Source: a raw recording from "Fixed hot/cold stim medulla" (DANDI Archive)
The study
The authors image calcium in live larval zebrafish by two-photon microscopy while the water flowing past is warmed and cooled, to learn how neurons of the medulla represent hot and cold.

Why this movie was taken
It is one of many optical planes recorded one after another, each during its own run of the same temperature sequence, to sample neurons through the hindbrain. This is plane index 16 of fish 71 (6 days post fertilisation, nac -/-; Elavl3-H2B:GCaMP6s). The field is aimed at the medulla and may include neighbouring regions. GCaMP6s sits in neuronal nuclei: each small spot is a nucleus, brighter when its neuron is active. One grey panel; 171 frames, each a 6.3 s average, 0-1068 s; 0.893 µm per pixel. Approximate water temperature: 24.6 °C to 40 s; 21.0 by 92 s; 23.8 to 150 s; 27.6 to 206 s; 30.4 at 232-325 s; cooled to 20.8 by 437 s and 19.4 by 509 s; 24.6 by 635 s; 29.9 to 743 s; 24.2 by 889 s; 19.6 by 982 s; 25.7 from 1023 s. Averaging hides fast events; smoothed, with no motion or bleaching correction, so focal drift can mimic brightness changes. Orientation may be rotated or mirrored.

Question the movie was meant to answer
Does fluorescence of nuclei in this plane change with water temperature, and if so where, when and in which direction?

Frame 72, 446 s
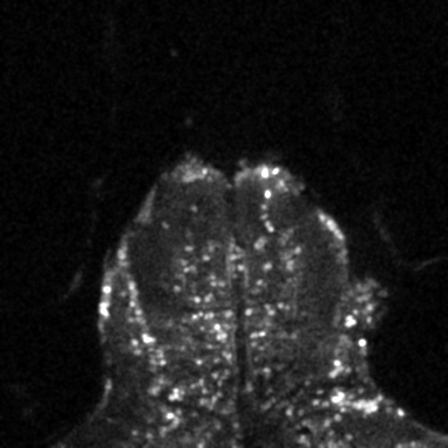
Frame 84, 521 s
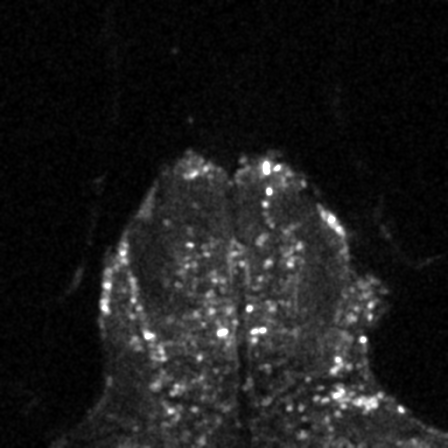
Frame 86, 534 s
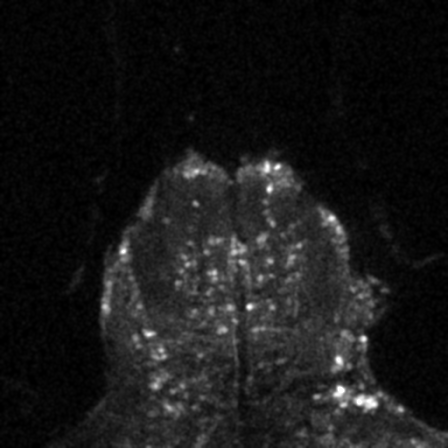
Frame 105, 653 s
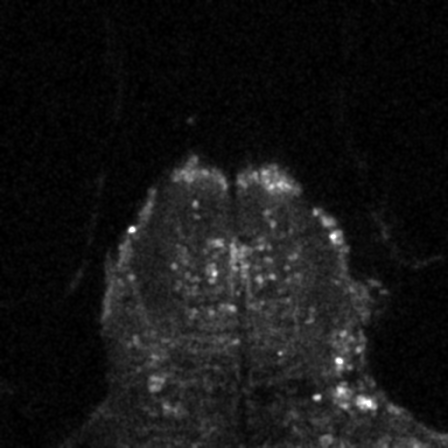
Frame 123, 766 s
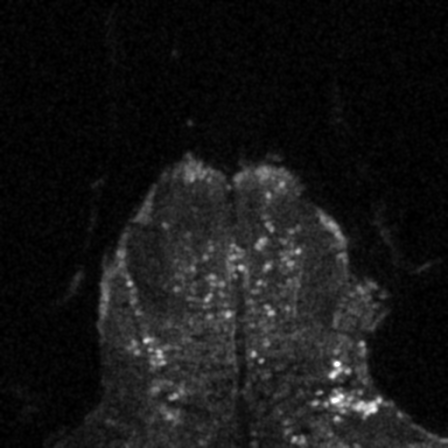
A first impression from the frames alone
Neighbouring cold-activated neurons in one outgrowth split into adapting and sustained types, and the split repeats. Seen: in the second and third cold periods the medial cluster brightens near 21 °C and fades by about 490-496 s and 974-986 s, while the water is still near 20 °C. The two outer nuclei stay bright to about 521 s and 993 s. All lie in one small structure, so a focal shift would have to remove one subgroup and spare its neighbours on both occasions. In the first cooling the outer nuclei peaked last (101 s). The outgrowth is uniformly dim in roughly the same layer at 24-30 °C (295-333, 609-635, 760-880, 1068 s). Inference: if it is a cranial ganglion, tonic and phasic cold coding may already separate at the sensory stage. If it is brain tissue, the split arises centrally.

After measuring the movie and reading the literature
Neighbouring cold neurons: one cluster bursts, two track temperature
In one plane of one larval zebrafish, three clustered neurons beside the hindbrain fired in bursts shared with the hindbrain and faded during each of three cold periods, while two neurons about 16 micrometres away followed water temperature more closely; what the bursts mean, and whether these are sensory neurons, is untested.

Tests that would settle the cause (tail recording, sensory-neuron marker, long cold hold) are missing, and one control weakened my own reading; both are stated below.

Seen. In a lateral outgrowth beside the hindbrain, 3 of 3 clustered nuclei fade more than 2 of 2 outer neighbours in 3 of 3 cold periods: in colds 2 and 3 they keep 0.24-0.44 of their peak, against 0.62-0.76. Cold 1 agrees but is weak, because its late frames include rewarming. The local texture is unchanged across the fading (0.96-0.97) and drops to about 0.5 at real plane jumps, so focus does not explain it. The first reader's labels are too clean. The outer pair also decline, rebound as the image begins to shift, and vanish with a plane jump. Two nearby nuclei are intermediate, and onset order reversed in cold 3.

What distinguishes the groups. Fast changes in the cluster follow the distant midline hindbrain at 0.75-0.82 per nucleus, against a shifted null of at most 0.27; the outer pair give 0.02-0.17. With cold-correlated midline pixels removed the cluster still gives 0.52-0.70 and the outer pair stay within their null. The outer pair are predicted by temperature level at R² 0.68-0.88 in held-out colds.

What went against me. The midline's ability to predict the cluster across colds (0.72-0.89) collapsed once cold-driven pixels were masked. It therefore does not show brain state rather than a shared cold response. The 0.95 correlation above 23 °C rests on about three events, the 584 s flare is at mismatched depth, and the outer pair too correlate about 0.6 above 23 °C.

Untested. The bursts may be swim attempts, arousal, a shared central cold response or phasic cold sensing. I favour central drive (65%) over phasic sensing (30%). Whether the outgrowth is ganglion or brain is unknown.

Generality. The structure was not found again in 5 movies opened. Three other movies show a spread of burst coupling among cold-period nuclei, not proven types, and the early/late index was not reproducible across the main field.

Known context. Costabile et al. 2023 (PMC10310322) already report cold-level, rate-of-change, behaviour-driven and mixed neurons in larval zebrafish, with sensory ganglia poorly covered. Only the side-by-side arrangement in this unidentified structure remains as new. Frames are 6.3 s averages, so timing within a burst is invisible; averaging could not by itself separate neighbours in the same frames.

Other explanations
1. Phasic and tonic cold cells side by side (first reader): about 30% as the cause. For: flares at 43 s and 401 s begin as cooling begins; the cluster fades as cooling slows; adding cooling rate to level raises its fit from 0.58 to 0.66; masking cold-driven pixels removed the brain reference's predictive edge. Against: level plus rate predicts the cluster only at 0.30-0.64 per nucleus, and its fast bursts coincide with even weakly cold-related midline pixels.
2. Central drive shared with the hindbrain: about 65%. Two forms, state or movement against a shared central cold response, cannot be separated here.
3. Focus, motion or optical mixing: under 5% for the fading. Scattered light or neuropil could add to the burst correlation: the empty background itself correlates 0.61 with the midline. Local background subtraction left the cluster at 0.75-0.82, and the outer pair and static nucleus did not follow.
4. Saturation or bleaching: under 3%; coupling is 0.87 without saturated frames, and the cluster returns fully in cold 3.
5. Ganglion or brain tissue: undecided; no marker. Left-side nuclei are only loosely similar (inner line 0.57-0.87, outer edge -0.09 to 0.70), not a clean mirror image.

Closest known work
Nearest: PMC10310322 (opened, selected passages; Costabile et al. 2023, eLife). Same: larval zebrafish with nuclear calcium imaging and temperature stimuli; temperature-, behaviour- and mixed-driven neurons, including cells excited by colder temperature (mostly hindbrain and midbrain) and cells following the rate of change; behaviour cells enriched in hindbrain. Different: sensory ganglia were poorly covered, and no adjacent pair in a lateral outgrowth appears in the passages read. Left as new: only the possible location and the side-by-side arrangement, in one plane of one fish.
PMC12151342 (opened): uses those mixed neurons in a behavioural model; no new imaging.
PMC4591370 (opened): mammalian cold endings combine an adapting and a static response in one ending.
PMC3671571 (opened): phasic and tonic cells coexist in rodent touch pathways.
PMC6078800: not available.

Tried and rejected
Focus or motion as the cause of fading: rejected. Field-wide early/late retention as a cell-type label: not reproducible in the main movie (rho -0.07), 0.24 in plane 14, -0.11 and 0.32 in two other planes of this fish, 0.25 and 0.48 in the other fish. Brain activity as a better cross-cold predictor than temperature: withdrawn as evidence for brain state after masking. The 584 s flare and the 0.95 warm correlation: demoted. Matching the outgrowth in plane 14: not possible with confidence.
Data handling: frames are 6.3 s averages of one smoothed plane, so zero lag means within about 6 s, and fast order of firing is invisible. Averaging and a slow nuclear indicator can stretch or merge bursts, but would not make neighbours in the same frames fade differently three times. No projection or excerpting was used. Fixed contrast clips the peaks.

